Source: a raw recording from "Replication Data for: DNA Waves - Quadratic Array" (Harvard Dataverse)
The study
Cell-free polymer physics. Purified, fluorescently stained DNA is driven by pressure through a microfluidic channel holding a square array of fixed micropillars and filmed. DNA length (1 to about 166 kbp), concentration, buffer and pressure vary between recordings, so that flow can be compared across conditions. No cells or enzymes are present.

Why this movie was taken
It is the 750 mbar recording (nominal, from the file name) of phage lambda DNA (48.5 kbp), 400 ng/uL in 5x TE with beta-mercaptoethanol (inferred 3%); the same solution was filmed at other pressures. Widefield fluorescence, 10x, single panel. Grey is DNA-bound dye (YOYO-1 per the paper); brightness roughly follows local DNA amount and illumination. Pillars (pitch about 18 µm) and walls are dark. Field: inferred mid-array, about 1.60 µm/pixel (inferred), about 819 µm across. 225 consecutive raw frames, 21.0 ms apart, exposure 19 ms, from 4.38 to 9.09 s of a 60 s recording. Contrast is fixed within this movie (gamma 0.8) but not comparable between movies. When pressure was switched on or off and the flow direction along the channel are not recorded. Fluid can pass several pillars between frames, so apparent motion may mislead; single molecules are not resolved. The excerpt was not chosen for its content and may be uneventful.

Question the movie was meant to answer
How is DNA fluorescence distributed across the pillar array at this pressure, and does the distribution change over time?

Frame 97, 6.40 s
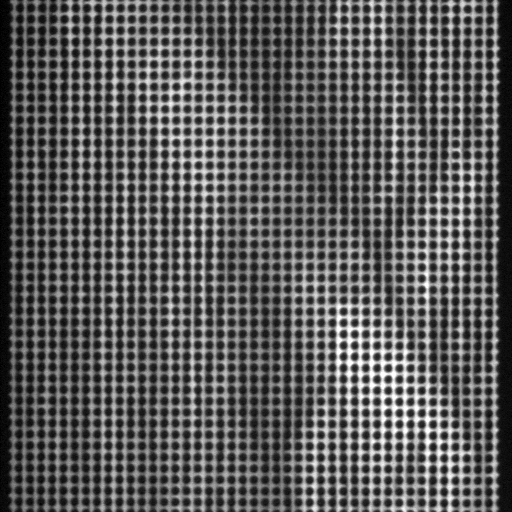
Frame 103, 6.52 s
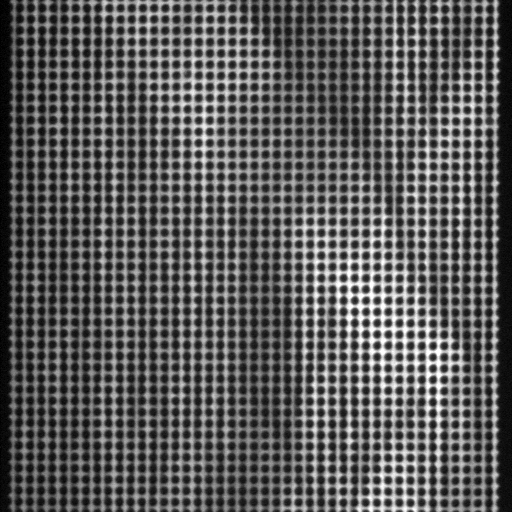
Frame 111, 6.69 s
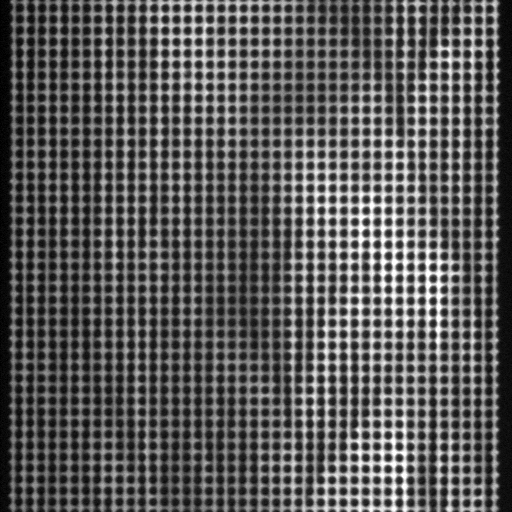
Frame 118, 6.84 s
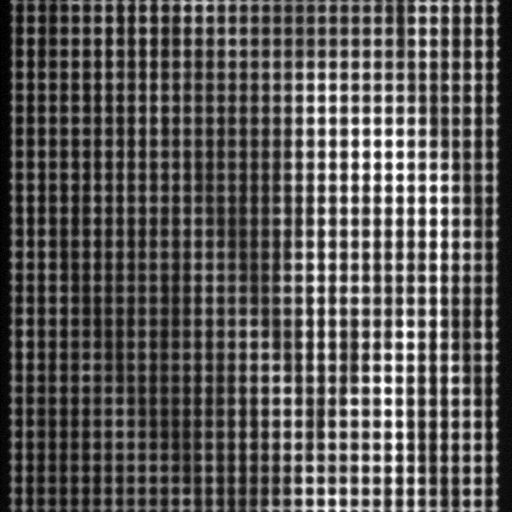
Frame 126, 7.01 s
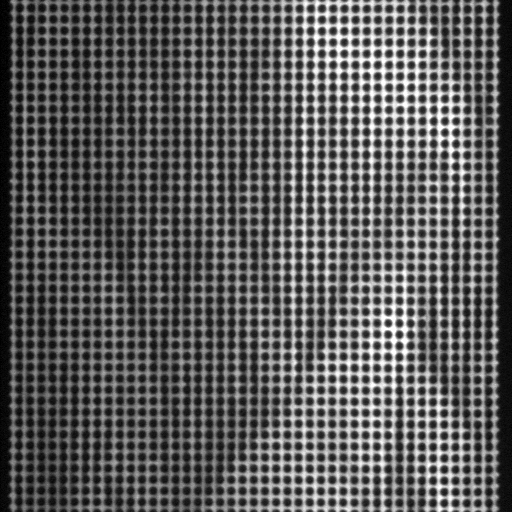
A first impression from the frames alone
Filling of the gaps between pillars is partly independent of local DNA amount. In the close-ups at 6.65-6.69 s, dim solution ahead of the wave has gaps between successive pillars nearly as bright as the open lanes, giving an even grid. Dim solution beside the wave's midline edge has distinctly dark gaps and stands out as lanes. Similar DNA brightness thus comes with two textures. A dim, smooth area right of the midline at 7.85-7.87 s, with streakier lanes around it, repeats this. The notes link gap filling mainly to dense regions. Exchange between lanes and dead zones may therefore be a second state variable, recording recent flow history such as vortex filling or emptying. That reading is inference.

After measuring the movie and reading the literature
Pillar gaps usually fill before DNA lanes peak
When waves of DNA sweep through a forest of tiny pillars, the sheltered gaps between pillars usually reach their fullest slightly before the open lanes do, so gap filling is not set by the amount of DNA alone.

Two limits first. No velocity or polarisation data exist for these files, so the cause is inferred, and the 2023 source paper could not be read.

DNA pushed through a square pillar array at 750 mbar forms density waves. The first reader noticed that equally dim DNA can look like an even grid or like separate lanes, and suggested that gap filling records flow history. The observation holds; the history reading holds only in part.

I fitted the pillar lattice and divided gap brightness by that of the equivalent throats. At matched lane brightness the ratio is 0.87 ahead of the wave and 0.64 beside its midline edge; the patch at 7.85 s repeats this (a first, misplaced box did not). Lane brightness explains 7% of the ratio's variance, where noise would allow about 91%. The ratio is a continuum, not two clusters. Filled gaps trace wave fronts.

A slow reservoir should lag its lane. Here gaps lead, by 21, 16 and 7 ms at 750, 1000 and 2000 mbar, in 18 of 18 blocks each. Cell by cell it is a tendency: at 750 mbar the gap peaks earlier in 1542 of 2596 events, in the same frame in 592, later in 462; at 2000 mbar it is earlier in 4770 of 10173. The lead is about 0.9-1.5 rows depending on how speed is measured, similar at all pressures. Future lane brightness predicts filling about as well as past.

Filled gaps are also lopsided. Their DNA lies along one diagonal on fronts sloping one way and the other diagonal on the opposite slope, in 30 of 30 distinct fronts at 750, 39 of 39 at 1000 and 44 of 44 at 2000 mbar, one recording each. Large-scale curvature has the wrong sign to cause this. Tilt raises explained variance only from 7% to 21%, so most variance is unexplained. At 100 mbar filling barely varies; pair-averaging the 750 movie in the same way does not remove its variation. Excerpts are short parts of one recording, so other devices and times are untested.

I infer that the flow turns diagonal at the front and flushes the gaps; vortex collapse remains possible. The nearest paper, PMC10893274, reports DNA-poor gaps, vortices that collect and shed DNA and left-right switching with diagonal streaks; PMC10603618 reports vortices vanishing just before a wave. What remains new is the matched-brightness measurement, the lead, and tilt following front slope. The 50 mbar file shows a different array.

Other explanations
Brightness alone sets filling (<3%): matched AUC 0.91, lane R2 0.07 against ceiling 0.91, hysteresis.
Focus, blur, illumination (<3%): equivalent sites; pillar-centre contrast 0.096-0.100; global time 0.5%; fixed maps cannot move with fronts.
Slow dead-zone memory as main cause (about 10%): predicts gap lagging lane; it leads in 18/18 blocks at three pressures. Past and future lane brightness predict held-out R about equally (0.138 v 0.130 at 750; 0.112 v 0.154 at 1000; 0.097 v 0.108 at 2000). Past brightness does add to the present alone (0.059), so some emptying time in the tail is not excluded.
Vortex mixing or collapse without net cross-flow (about 20%, overlaps the best explanation): published for related arrays just before waves; 10x images cannot separate it. Slope-dependent tilt favours cross-flow.
Motion blur or frame averaging (<5%): along-flow smear cannot give tilt that flips with slope. Pair-averaging the 750 movie as in the 100 mbar file leaves R sd 0.154 v 0.157 and lag 1.07 raw frames, so averaging does not explain the quiet control.
Large-scale curvature leaking into Q (<5%): it has the opposite sign (-0.011, +0.011).
Dye orientation effects on brightness: not tested.

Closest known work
Nearest: PMC10893274 (opened), same group, quadratic array, lambda DNA. Same: DNA-poor gaps along the flow between switching events, cyclic accumulation and shedding of DNA in the two gap vortices, left-right switching with diagonal streaks. Left as new: the gap-to-lane ratio at matched brightness, the gap lead, and tilt sign following front slope; none seen in the passages read.
PMC10603618 (opened), triangular pillars. Same: vortices entangle, mix and vanish immediately before a wave, with abrupt DNA accumulation; two mirror wave types for circular pillars. This already gives the order 'gap event, then wave' qualitatively. Different: pillar shape; no filling against density.
Kawale et al. 2017 (not opened; described in both): dead-zone build-up and washing, no device-wide waves.
PMC13176011 (opened by keyword): porous-media simulations; nothing on gap filling and waves.

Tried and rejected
Two discrete textures: broad continuum instead. Gap lagging lane: leads in 18/18 blocks at three pressures. Past as the special predictor: future does as well or nearly. Focus or illumination. Curvature artefact. Averaging artefact. 'Nearly fixed distance of 1.4 rows' from my first draft: narrowed, since gap-pattern speed gives 0.9-1.1 rows and other row separations change it. At 100 mbar lags are unstable (throat-node +20 ms, gap-throat -45 ms, gap-node -5 ms), so no lag is claimed there. Misplaced 7.85 s box corrected in a check. First lattice fit gave no output, redone. 50 mbar file: different array from its label.

